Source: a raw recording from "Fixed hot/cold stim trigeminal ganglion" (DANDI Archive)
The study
Larval zebrafish are imaged by two-photon microscopy while flowing water is warmed and cooled in a fixed sequence, to study neuronal responses to heat and cold. Several planes were recorded per fish, each with its own run. The trigeminal ganglion holds the head's somatosensory neurons.

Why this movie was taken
It is one recording of many, not chosen for what it shows. Fish 83, 6 days old, nac -/-; Elavl3-H2B:GCaMP6s, plane index 1, aimed at the trigeminal ganglion; neighbouring brain and ganglia may be included, and nothing in the frames is labelled. Nuclear GCaMP6s brightens as calcium rises. The file name says 'vglut', possibly a second label. Single grey panel, 0-1073 s, 198 frames, each averaging 5.4 s, so brief events are blurred. Pixels 0.434 µm (field about 167 µm); smoothed, fixed contrast, no motion or bleaching correction. Sideways or depth shifts can mimic activity. Water: about 24 °C, 18 by 76 s, 25 by 102 s, 31 by 160-171 s, 28.6 at 193 s, 34 at 224 s, 32 until 319 s, 18 from 410 to 495 s, 25 from 540 to 621 s, 32 from 661 to 727 s, 25 by 806 s, 18 from 920 to 969 s, 29 by 1020 s, 25 at 1050 s, 33 at the end.

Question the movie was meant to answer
Do any nuclei change brightness with water temperature, which, where and when, and can this be told from tissue movement?

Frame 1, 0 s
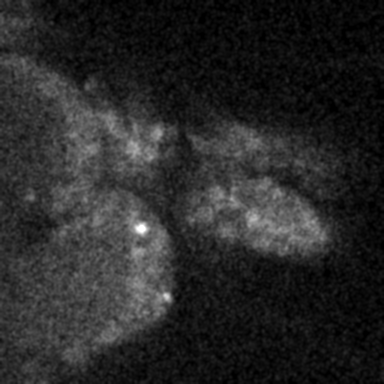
The trigeminal ganglion is the head's thermal relay: its neurons send one branch to the skin and another into the hindbrain. In larval zebrafish, some of its neurons respond to noxious heat, with Trpv1 a known heat receptor in nociceptors [PMC12633415], while the cold sensors are less settled. Firing admits calcium, which spreads into the nucleus and brightens H2B-GCaMP6s, with a delayed rise and decay. The coming warm and cool steps test whether particular neurons follow heat, cold or the change itself.

The broad, rounded tissue is probably brain, with densely packed, dim nuclei strongest along its margin. Beside it, in a notch of its outline, lies a looser cluster with a few brighter nuclei. Across a dark gap sit a compact oval cell mass and a fainter band alongside it. The trigeminal ganglion lies next to the anterior lateral line ganglion [PMC5868122], so the oval and band could be these two neighbours; position alone does not decide, and the cluster stays a third candidate.

At about 24 °C, before the first cooling, most nuclei show low, uneven signal. Two compact spots near the brain's edge stand out, one very bright. They may be active neurons, strong expressers or non-neuronal bright material; one frame cannot separate these. This is the baseline: a real response should change single nuclei while their neighbours keep their brightness and position.

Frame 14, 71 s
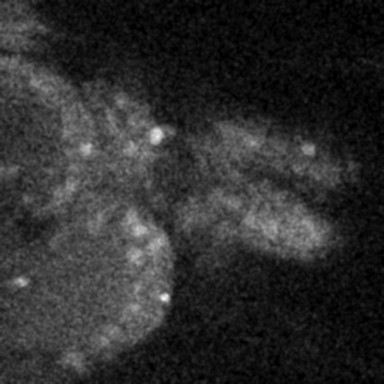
A few scattered neurons probably raise their calcium as the water cools toward 18 °C, while most of the tissue stays quiet. The nucleus at the outer edge of the loose cluster brightens gradually from about 33 to 71 s as its neighbours hold position. Late in the cooling, others join: one deep in the brain by 60 s, then one at the brain-cluster border and one in the outer band, bright at 71 s. Another near the brain's notch is bright at 60 s but largely faded by 71 s, so not all are sustained. Cold-driven firing fits this timing, but one cooling step cannot exclude spontaneous activity, and the band's slightly clearer outline at 71 s leaves room for a small depth shift.

The oval mass shows no distinct responding nucleus. Its texture changed between 0 and 11 s, as the brightest spot was lost, so the tissue probably shifted in depth; the 0 s frame is a poor baseline, and 11-33 s serves better.

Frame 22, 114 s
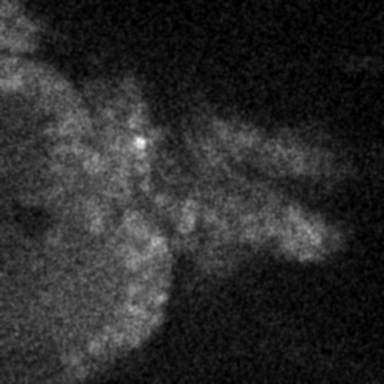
Rewarming from 18 to 25 °C coincides with loss of the candidate cold signals, but the tissue also moves in depth, so neural switch-off is not established. At 76 s, when the water is coldest, the neuron at the brain-cluster border is at its brightest, the deep-brain and outer-band nuclei are still bright, and another lights up along the brain margin. All four are gone by 87 s. Falling calcium as cold drive ends could do this, yet the cluster and oval change texture in the same step, so these nuclei may simply have left the plane.

The cluster-edge nucleus fades more gradually, from 76 to 98 s, while one near the brain's notch is brightest at 87-98 s, which does not follow cold alone.

Between 98 and 114 s a larger shift is clear: the oval changes shape, the compact brain-edge spot nearly vanishes, and tissue appears in the gap. The bright cluster nucleus now lies between the two earlier ones, so its identity is uncertain.

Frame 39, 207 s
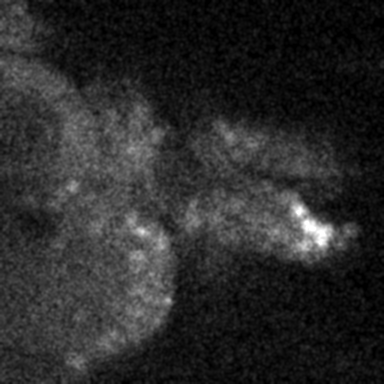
A group of neighbouring neurons at the outer end of the oval mass very probably fires in brief bursts as the water warms. Still quiet at 158 s, they are brilliant at 163 s, at about 31 °C, weaker at 168 s and back to baseline by 174 s as the water slips toward 28.6 °C. An overlapping group is bright again at 207 s, during the second warming, while one brain nucleus starts to brighten too.

Depth shifts at 158-174 s, but the plane at 147-157 s and at 201 s closely resembles that at 207 s and the tip is dim in all of them, so movement alone is a poor explanation. In another larva given the same sequence, nuclei of the corresponding mass also lit at 163 s and faded over about two frames in steadier tissue, so a fall this fast can be the end of a real burst. Heat-gated channels such as Trpv1 could drive the bursts, but so could touch or water motion during a heat-evoked struggle. The bursts therefore do not show whether this mass is trigeminal or lateral line.

One neuron at the brain-facing end of the adjacent band climbs from 174 s, peaks at 191 s and falls by 201 s. That could be a delayed response to warming or a response to the dip, though the displaced tissue may also have revealed it. The bright cluster nucleus fades by 163-174 s, either from falling calcium or from leaving the plane.

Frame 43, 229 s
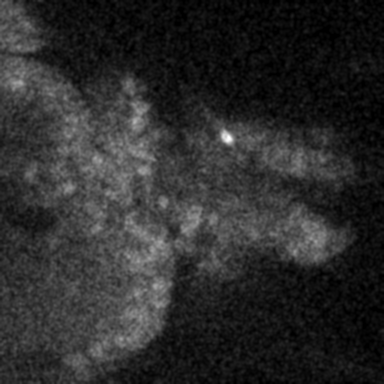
The heat-linked neurons at the oval's outer tip finish a brief burst before the heat peak. Still bright at 212 s in nearly unchanged tissue, they are weaker at 218 s and near baseline by 223-229 s, although the water is warming to 34 °C. This stepwise fade resembles the one after 163 s, and most of it comes before the larger tissue shift at 218-223 s, so falling calcium is likely. The plane then moves, as the brain-edge spot fades and the oval and brain margin change shape, so whether these neurons fire again at the peak is unknown.

A brain nucleus is brightest with the tip at 212 s, dims with it at 218 s and recovers partly at 223 s. Shared timing suggests that brain and tip took part in one event, such as a struggle, though nothing here records movement of the tail.

The cell at the brain-facing end of the adjacent band, in the same place as the one that peaked at 191 s, rises at 223 s and is brilliant at 229 s, just after the peak, while its neighbours stay dim. A second appearance after a warming favours a delayed heat response, but the same drift also recurs and could have brought a bright nucleus into view.

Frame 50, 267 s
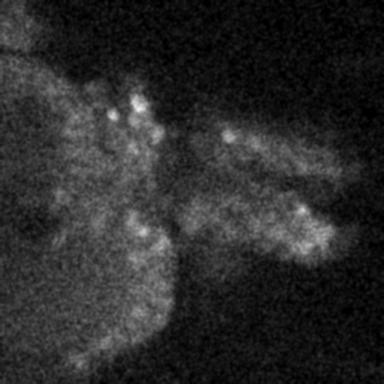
The adjacent-band neuron's signal decays after the heat peak, while nuclei in the loose cluster become bright during the roughly 32 °C hold. The band cell stays brilliant to 240 s, then falls steadily through 251 s to about half its peak by 261-267 s. A smooth decline in place over tens of seconds fits an outlasting or adapting response better than a sudden loss of focus, although the tissue is moving back slowly over the same period.

The cluster's outer nucleus starts to rise at 223 s, is moderate at 234-245 s and jumps to its brightest at 251-256 s, before fading slowly. A smaller neighbour brightens from 256 to 267 s, and the innermost nucleus of the brain-cluster border strengthens from 256 s. Sustained warmth could recruit these cells, but the returning plane could also reveal them; the jump at 251 s in particular comes as small nuclei in the gap fade and the cluster changes texture.

The oval's outer end, including one distinct nucleus, brightens at 267 s without a new temperature step. After a faint flash at 245 s, this suggests the tip neurons keep firing now and then in warmth. One brain-margin nucleus is bright only at 256-261 s.

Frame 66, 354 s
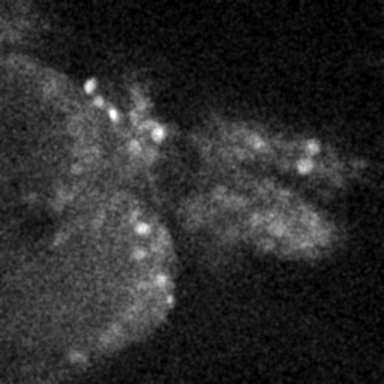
Cooling neurons probably begin to respond here, as water falls from 32 °C after 319 s to roughly the mid-20s. A cluster nucleus facing the gap and the outermost nucleus of a small chain at the brain-cluster border are weak at 310 s, then climb through 327 and 338 s to become brilliant at 354 s. This gradual rise in place suits accumulating nuclear calcium better than an abrupt depth shift. The border and outer band also held cold candidates in the first cooling, though cell identity is unproven.

Two outer-band neurons brighten too, but one is clear by 310 s, before cooling, so cold alone did not start it. The chain's innermost nucleus climbed during the warm hold, from moderate at 267 s to brilliant by 305 s, so cooling did not recruit it.

The oval's tip nuclei fire in separate short bursts during warmth: at 267-272 s, for a single frame at 288 s, and more weakly at 310 s. At 288 s a brain nucleus flashes with them, while the rest of the tissue looks the same one frame earlier and one frame later. Drift cannot easily produce that, so intermittent, shared activity is more likely, and the bursts are not seen once cooling is under way. Other brain-margin nuclei vary inconsistently.

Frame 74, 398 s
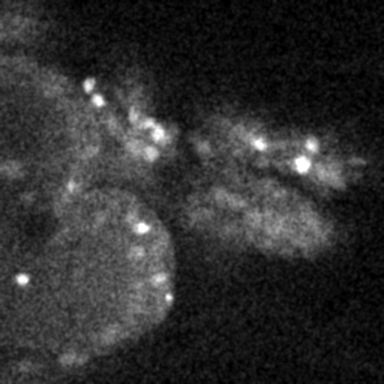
Neurons in several places are probably being recruited by cold as the water falls toward 18 °C. The clearest pair is in the outer band: its two nuclei are similarly bright until 381 s, then one climbs to brilliance by 398 s while its neighbour holds steady. A mid-band nucleus rises over the same frames. That selective rise in nearly unmoved tissue fits calcium accumulating in particular cells better than drift, although one of the pair was already bright before cooling, so cold may add to ongoing activity.

A deep-brain neuron, absent at 381 s, appears at 392 s and strengthens at 398 s. A deep-brain nucleus also lit late in the first cooling; if it is the same cell, it may respond only near the coldest temperatures, perhaps as a central target of cold input.

At the brain-cluster border, the outermost chain nucleus stays bright and the middle one brightens, but the inner one fades by 376 s. Cluster texture changes gradually, so some drift remains. The oval shows no distinct responder, consistent with its tip neurons preferring warmth.

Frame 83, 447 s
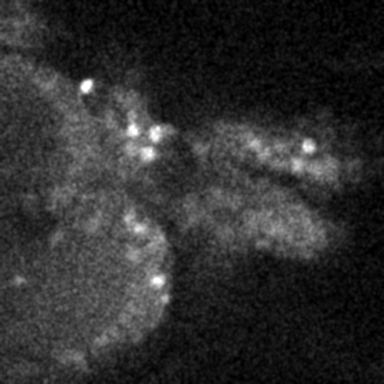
With the water at 18 °C from 410 s, the candidate cold neurons diverge, probably into those that respond to cooling and adapt and those that keep firing in steady cold. The outer-band neuron that climbed during cooling saturates the picture until about 430 s, which hides any early decline, then fades in place to 447 s, while its neighbour stays bright. The middle chain nucleus weakens slowly from 398 s, falls steeply after 419 s and is gone by 430 s, yet the outermost remains brilliant. These opposite courses in adjacent cells, over tens of seconds, fit calcium decay better than drift alone.

In the cluster, the lower nucleus peaks at 414-425 s and then declines slowly, the gap-facing one persists, and an inner one emerges from 425 to 436 s, perhaps recruited late.

The deep-brain nucleus, brilliant until 414 s, fades over two or three frames and is dark by 430 s, then flickers weakly at 441-447 s. A burst ending is as likely as movement, although other faint deep spots fade with it. Firing that stops and restarts at a steady 18 °C suggests intermittent activity during cold rather than a readout of temperature. The brain-edge spot dims by 447 s, indicating some drift. The oval still shows no clear cold responder.

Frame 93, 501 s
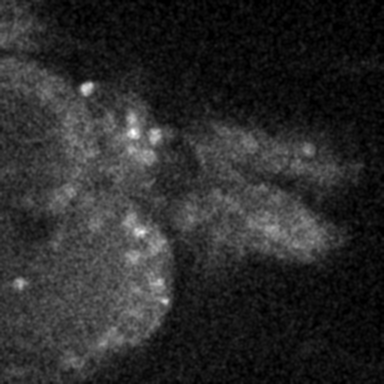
The candidate cold neurons that had kept firing now probably adapt too, because most of their decline comes while the water is still at 18 °C, before warming starts after 495 s. The remaining bright outer-band neuron fades in place, step by step, from 447 to 501 s. The cluster's lower nucleus dims by about 474 s, its gap-facing neighbour weakens more slowly, and the outermost chain nucleus drops from brilliant to moderate by about 474 s. This revises my split at 447 s: these cells look slowly adapting rather than steadily active. The surrounding band also dims by 501 s, so part of its neuron's loss may be depth drift.

The inner cluster nucleus stays bright, and the one beside it strengthens by 490-501 s, perhaps from continuing local activity.

A brain-margin nucleus holds, with some flicker, until 485 s, then fades by 501 s. The deep-brain nucleus, dark from 458 s, starts to rise again by 495 s, before warming, and is clear at 501 s. Heat therefore did not start it; like its flicker at 441-447 s, this looks like intermittent firing within the cold period. The oval still shows no distinct responder.

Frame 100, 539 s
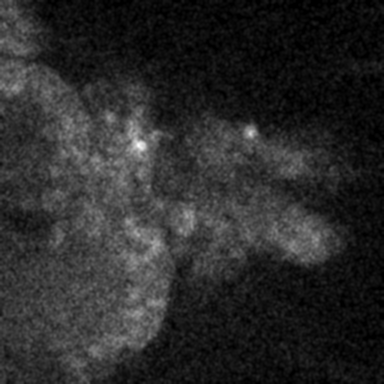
Tissue displacement dominates as the water rewarms from 18 to 25 °C, so most changes here cannot be assigned to neurons switching on or off. The brain-edge spot dims at 523 s and is gone by 539 s, while the oval loses its elongated outline and tissue fills the gap. The first 18-to-25 °C rewarming produced a very similar change, and the steps to 31 and 34 °C were also followed by shifts in this direction. The movement therefore follows warming in general, perhaps through thermal expansion of the mount or tissue. Repeating with temperature is not enough to prove a neural response.

A brain-margin nucleus becomes brilliant at 523 s while nearby nuclei change little, a plausible brief burst during warming. It fades over about three frames and is lost by 539 s, which could be falling calcium, loss of focus or both. In the cluster, a second nucleus appears beside the bright one at 534 s and is the brightest left at 539 s, so these are two cells.

A cell in the band beside the oval emerges at 534 s and is bright at 539 s, either warm-recruited or newly in focus. The oval's outer tip shows no distinct firing nucleus.

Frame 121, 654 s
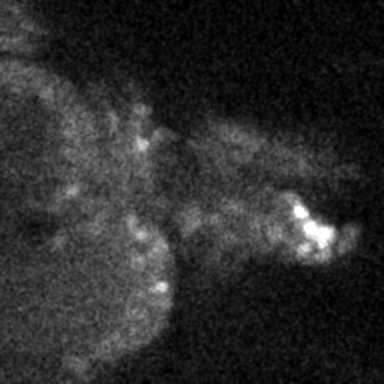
Heat-linked neurons at the oval's outer tip very probably burst again as the water warms from 25 toward 32 °C. They stay indistinct throughout the 25 °C hold and remain so at 648 s, at about 30 °C, but by 654 s (about 31 °C) several adjoining nuclei are brilliant, much the same set as at 163 s. Onset at a similar temperature in two warmings points to recruitment close to 30-31 °C; Trpv1 remains only a candidate, and a heat-triggered struggle could also drive them.

The tissue crept back toward its earlier position through the 25 °C hold and lay in nearly the same plane for several frames before 654 s, with the tip dim throughout. The rest of the oval and the adjacent band also brighten little. Drift alone therefore poorly explains the flash, although the tip's outline does change by 654 s and may alter which nuclei are seen.

The band cell seen at 539 s persists at 556 s but is gone by 577 s at steady 25 °C, so it is not a sustained warmth detector. The bright cluster nucleus holds through 615 s, then dims during warming. A brain-margin nucleus and a deeper brain nucleus brighten with the tip at 654 s, so the event may not be confined to the ganglion.

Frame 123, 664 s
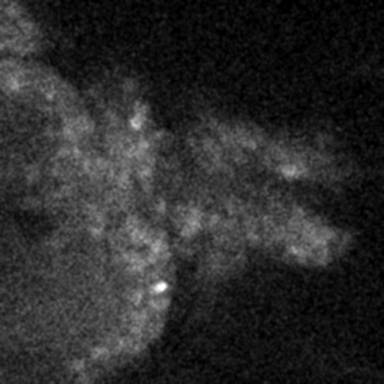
The heat-linked neurons at the oval's outer tip fall silent again just as the water reaches 32 °C, most likely because a brief burst has ended. At 659 s the same nuclei persist as a much fainter pattern, and by 664 s that pattern has almost gone. The signals after 163 and 212 s faded on the same schedule, and in another larva the corresponding mass fades as quickly in steadier tissue. The brain nucleus that brightened at 654 s dims as well. The tissue is also moving, as the cluster and brain change texture, so defocus may remove part of the signal, but it is not needed to explain the loss. Reaching and holding 32 °C does not by itself keep these neurons active, so they do not behave as tonic warmth detectors.

A neuron on the oval-facing side of the adjacent band appears at 659 s and is broader at 664 s. The brain-margin nucleus becomes brilliant in place. Warmth could drive both, but movement could equally bring them into focus. The bright cluster spot at 664 s lies farther out than the earlier one, so it is probably a different nucleus.

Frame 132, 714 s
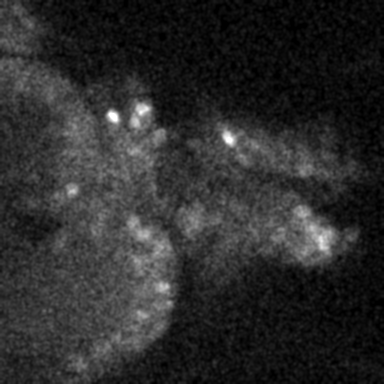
Neurons at the oval's outer tip fire in repeated short bursts during sustained warmth rather than continuously. Indistinct from 675 to 691 s, they are brilliant for one frame at 697 s, dim again at 703 s, and bright at 708-714 s, although the water stays near 32 °C. The tissue barely changes between these frames, so switching the same nuclei on, off and on by drift is unlikely. A brain nucleus brightens with them at 697 and 714 s, as one did in the earlier warm period. Bouts of struggling would fit, with the tip neurons either driving them or sensing them; the frames record no behaviour.

The neuron at the brain-facing end of the adjacent band rises from faint at 681 s to brilliant at 686 s, then holds through 714 s. A cell in this place also lit after both peaks of the first warming, at 191 and 229 s, so a delayed warm response is plausible, though drift that repeats with heating could reveal it too.

At the brain-cluster border, the inner chain nucleus climbs from 697 to 714 s beside a brightening pair in the cluster. The same nucleus and a cluster neighbour also brightened in the earlier 32 °C hold, which suits recruitment by sustained warmth, although the tissue drifts back similarly each time. The brain-margin nucleus is gone at 675 s, bright at 703-708 s and dimmer at 714 s, so it does not track temperature.

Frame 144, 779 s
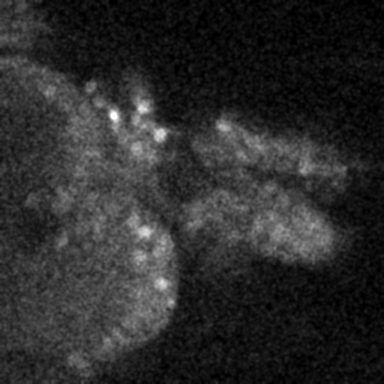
A cluster neuron facing the gap probably responds again as the water cools from 32 °C after 727 s to roughly the upper 20s. Faint at 714 s, it climbs gradually in place and is among the brightest cluster nuclei by 779 s. A cell in a similar position rose during the second cooling, which strengthens the case for a cooling response, though its identity is unproven. The outer nuclei of the border chain also emerge, more weakly. The chain's inner bright nucleus stays bright throughout, so it does not report cooling.

The oval's tip neurons dim at 719 s, burst again at 724-730 s as cooling starts, fade by 735 s, flash once more at 746 s, still at about 31 °C, and are quiet by 757 s. The brain nucleus that brightened with them before does so again at 730 and 746 s and is dark between. Short shared bursts explain this flicker better than a shift in depth, because the surrounding tissue changes little from frame to frame. The end of the bursts fits falling heat drive, although the oval's outline is changing slowly as well. The adjacent-band neuron loses much of its brightness before cooling and partly recovers at 751 s, consistent with adaptation or drift.

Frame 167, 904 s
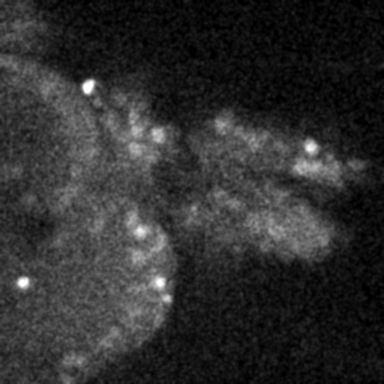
Cold-responsive neurons very probably fire again as the water cools from 24 toward 18 °C, now for a third time. The upper nucleus of the outer-band pair, faint at 861 s, climbs step by step from 871 s, soon after this cooling begins, and is bright by 882 s while the tissue holds still; the nuclei beside it follow at 893-904 s. The outermost nucleus of the border chain is still modest at 882 s, then brilliant at 904 s in the same place. The oval shows no distinct responder. Its outline and the brain margin change little from 861 to 904 s, so drift alone poorly explains such selective brightening.

A deep-brain nucleus, absent at 882 s, is as bright as the chain nucleus at 904 s. Deep-brain signals also appeared in both earlier coolings, each time near or below 21 °C and never in warmth. That supports a central neuron whose activity is permitted by strong cold, if it is the same cell.

The cluster's gap-facing neuron fades during the roughly 25 °C period and partly recovers at 904 s, consistent with adaptation and renewed cooling. However, the whole cluster loses contrast at 861-882 s, so depth movement contributes. Its inner nucleus peaks at about 835 s, without a clear thermal match.

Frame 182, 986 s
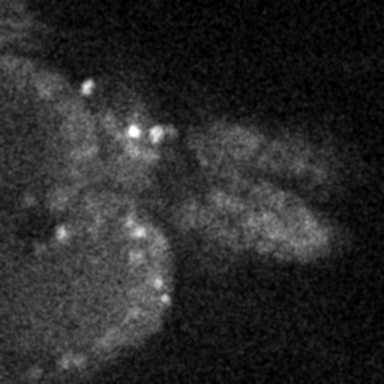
Some cold-linked neurons probably adapt while the water holds at 18 °C, and others do not. In the outer band, the lower nucleus peaks at 931-937 s and fades first, by 948 s; the upper one holds until about 958 s, then weakens in place by 970 s, before warming is under way. Its loss by 986 s comes with a changed band texture, so displacement probably contributes. The outermost chain nucleus drops a little from its 904-915 s maximum but stays bright through 980 s, so here it keeps responding to steady cold for over a minute.

From 926 to 937 s, several brain nuclei and part of the margin brighten together, then are lost by 948 s. The oval and brain outlines barely change, so a brief, coordinated brain burst, perhaps linked to a movement attempt, is the better reading, although a transient depth shift is not fully excluded. The deep-brain neuron takes part: it is bright at 904 s, weak at 920 s, bright again at 931-937 s and dark from 948 s, all at or near 18 °C. It therefore does not report cold level; it fires intermittently, but so far only when the water is cold.

An inner cluster nucleus rises from 904 s, is brilliant from 926 s and remains bright into rewarming, so it does not simply report cold. The oval shows no distinct responder.

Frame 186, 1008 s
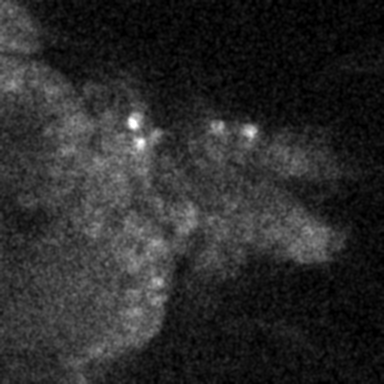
Tissue movement again dominates as the water warms from about 20 °C to the upper 20s, so most of the apparent switching cannot be read as neurons starting or stopping. The brain-edge spot dims at 991 s and is almost gone by 997 s, then the oval loses its elongated outline and tissue fills the gap. This is the third warming from 18 °C to do so, and the steps above 25 °C were followed by similar shifts, which makes a shift in depth linked to warming very likely.

The cluster's bright nucleus is lost by 997 s, and two others take its place on either side, one brilliant by 1002 s and one by 1008 s. These are probably different cells entering the plane. The deeper brain nucleus holds until 997 s and has nearly vanished by 1002 s, in the same step as the shift, so it has probably left the plane.

In the band beside the oval, one neuron on the side facing away from the oval lights up at 1002 s and a second joins by 1008 s. A band cell in the first one's place also appeared in the second rewarming from 18 °C, so recruitment by warming is plausible, but the repeated shift could reveal the same cells. The oval's tip still shows no distinct heat response.

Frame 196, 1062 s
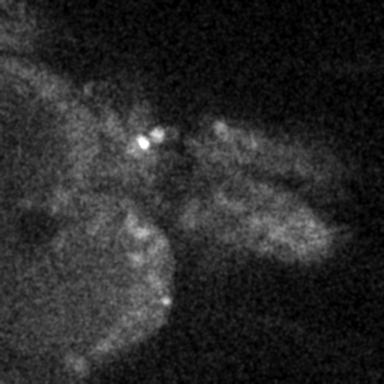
Two neighbouring neurons at the brain-facing end of the band beside the oval probably respond to the preceding warming, with a delay. They emerge by 1035 s and are brilliant at 1046-1051 s, as the water falls from its 29 °C peak toward 25 °C. The tissue at 1046 s looks much as it did at 1008 s, yet one nucleus in the same place is far brighter and the band's outer nucleus has faded out. That selective change argues for calcium rather than drift alone. A nucleus in this place also lit at 180-196, 229 and 686 s, each time at or after the end of a warming, so the pattern now recurs a fourth time. A response to the fall from the peak is possible here, but not at 686 s, when the water was steady. Their near-loss by 1062 s comes with a large shift, so it does not time their switch-off.

The oval is elongated again and the brain-edge spot returns, although rewarming has begun. Displacement therefore lags temperature or follows its recent change, rather than tracking it directly. The cluster pair's brightening may be partly refocusing. At roughly 29 °C, the oval's tip still shows no distinct heat response.

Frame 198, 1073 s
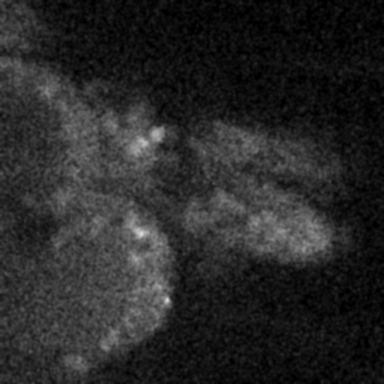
The tissue is still shifting as the water reaches its final 33 °C, and no neuron clearly switches on with this heat. The oval's outer tip shows no distinct bright nuclei, although neurons there were brilliant near 31 °C in both earlier warmings. The plane here resembles cool and early-warming frames more than any earlier hot one, and the oval's outer part is rounder by 1073 s, so the tip neurons may lie outside it. They also fired only in short bursts with quiet gaps, so a few seconds without one is weak evidence. The missing repeat leaves heat-linked firing very probable, but shows that heat does not drive it every time it can be seen.

In the cluster, the inner nucleus of the pair falls from brilliant to moderate over 11 s, while its outer partner dims less; falling calcium or defocus could do this. The last adjacent-band neuron is lost by 1068 s, and the brain-margin patch largely holds.

Across the recording, the selective rises during cooling in the outer band and border chain, and the brief tip bursts between near-identical frames in warmth, best separate calcium from movement. Which mass is the trigeminal ganglion is unproven.

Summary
Trigeminal neurons carry skin temperature signals into the hindbrain, and firing admits calcium that brightens nuclear GCaMP6s. Here a few scattered nuclei changed while most tissue stayed dim, in two clearly different styles.

During cooling, nuclei in the outer band and at the brain-cluster border rose over tens of seconds (about 60-76, 327-398 and 871-904 s). Most faded during steady 18 °C (430-501 and 940-970 s), which suggests adaptation, although the outermost chain nucleus stayed bright to 980 s and late fading overlapped with drift. A gap-facing cluster neuron rose in all three coolings. A deep-brain nucleus lit intermittently, but only near or below 21 °C.

In warmth, neighbouring nuclei at the oval's outer tip fired in short bursts. The strongest came near 31 °C (163, 207-212 and 654 s), with weaker ones during the 32 °C holds (267-272, 288, 310, 697, 708-714, 724-730 and 746 s). A brain nucleus often flashed with them. No burst was seen at about 29 °C near the end or at the final 33 °C.

The tissue also moved: a shift in depth followed every warming, at all temperatures, and slowly reversed afterwards. Some cluster and brain nuclei varied without following temperature.

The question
Yes for some nuclei. The best evidence for cooling is selective: at 381-398 s one outer-band nucleus climbed while its neighbour stayed steady, and at 871-904 s an outer-band nucleus and then the outermost border-chain nucleus brightened while outlines barely changed.

Heat-linked firing at the oval's tip is very probable. The tip switched on and off between near-identical frames (288 and 697 s), and frames in nearly the same plane at lower temperature show it dim. Its loss over two frames matches the decay of such bursts in another larva whose tissue was steadier, so drift is not needed to explain it. However, bursts are not a measure of temperature: they may report or drive struggling, and in two other larvae the corresponding mass sometimes burst outside warmth.

Cell identity across steps is unproven. Cold responders lay in the band and bursts in the oval in those two larvae as well, so these are probably two different ganglia, perhaps trigeminal and anterior lateral line, which lie side by side [PMC5868122]; which is which cannot be told here.

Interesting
1. The oval's tip and a brain nucleus flashed together in warmth (for example at 212, 288, 714 and 746 s), and the brain nucleus was also active in cold but almost silent between. A shared state such as struggling would explain this. Fairly sure of the shared timing, unsure of the cause; tail recording with paralysed controls would test it.

2. Cold-linked neurons faded at different rates at constant 18 °C, one from about 430 s and its neighbour mainly after 447 s, so they may encode cooling with different degrees of adaptation. Moderately sure; repeated cold steps of different lengths, with volumetric imaging and a calcium-independent nuclear marker, would test this.

3. A nucleus at the brain-facing end of the band lit late in or after four warmings (191, 229, 686 and 1046 s). It could be a delayed warm responder, but the tissue shifts follow warming with the same delay. Low to moderate confidence; depth-corrected imaging would decide.

4. A deep-brain nucleus fired on and off, but only in cold, and joined several brain nuclei in a burst at 926-937 s. Cold may permit rather than drive its firing. Moderately sure; longer cold holds would show whether it keeps firing.

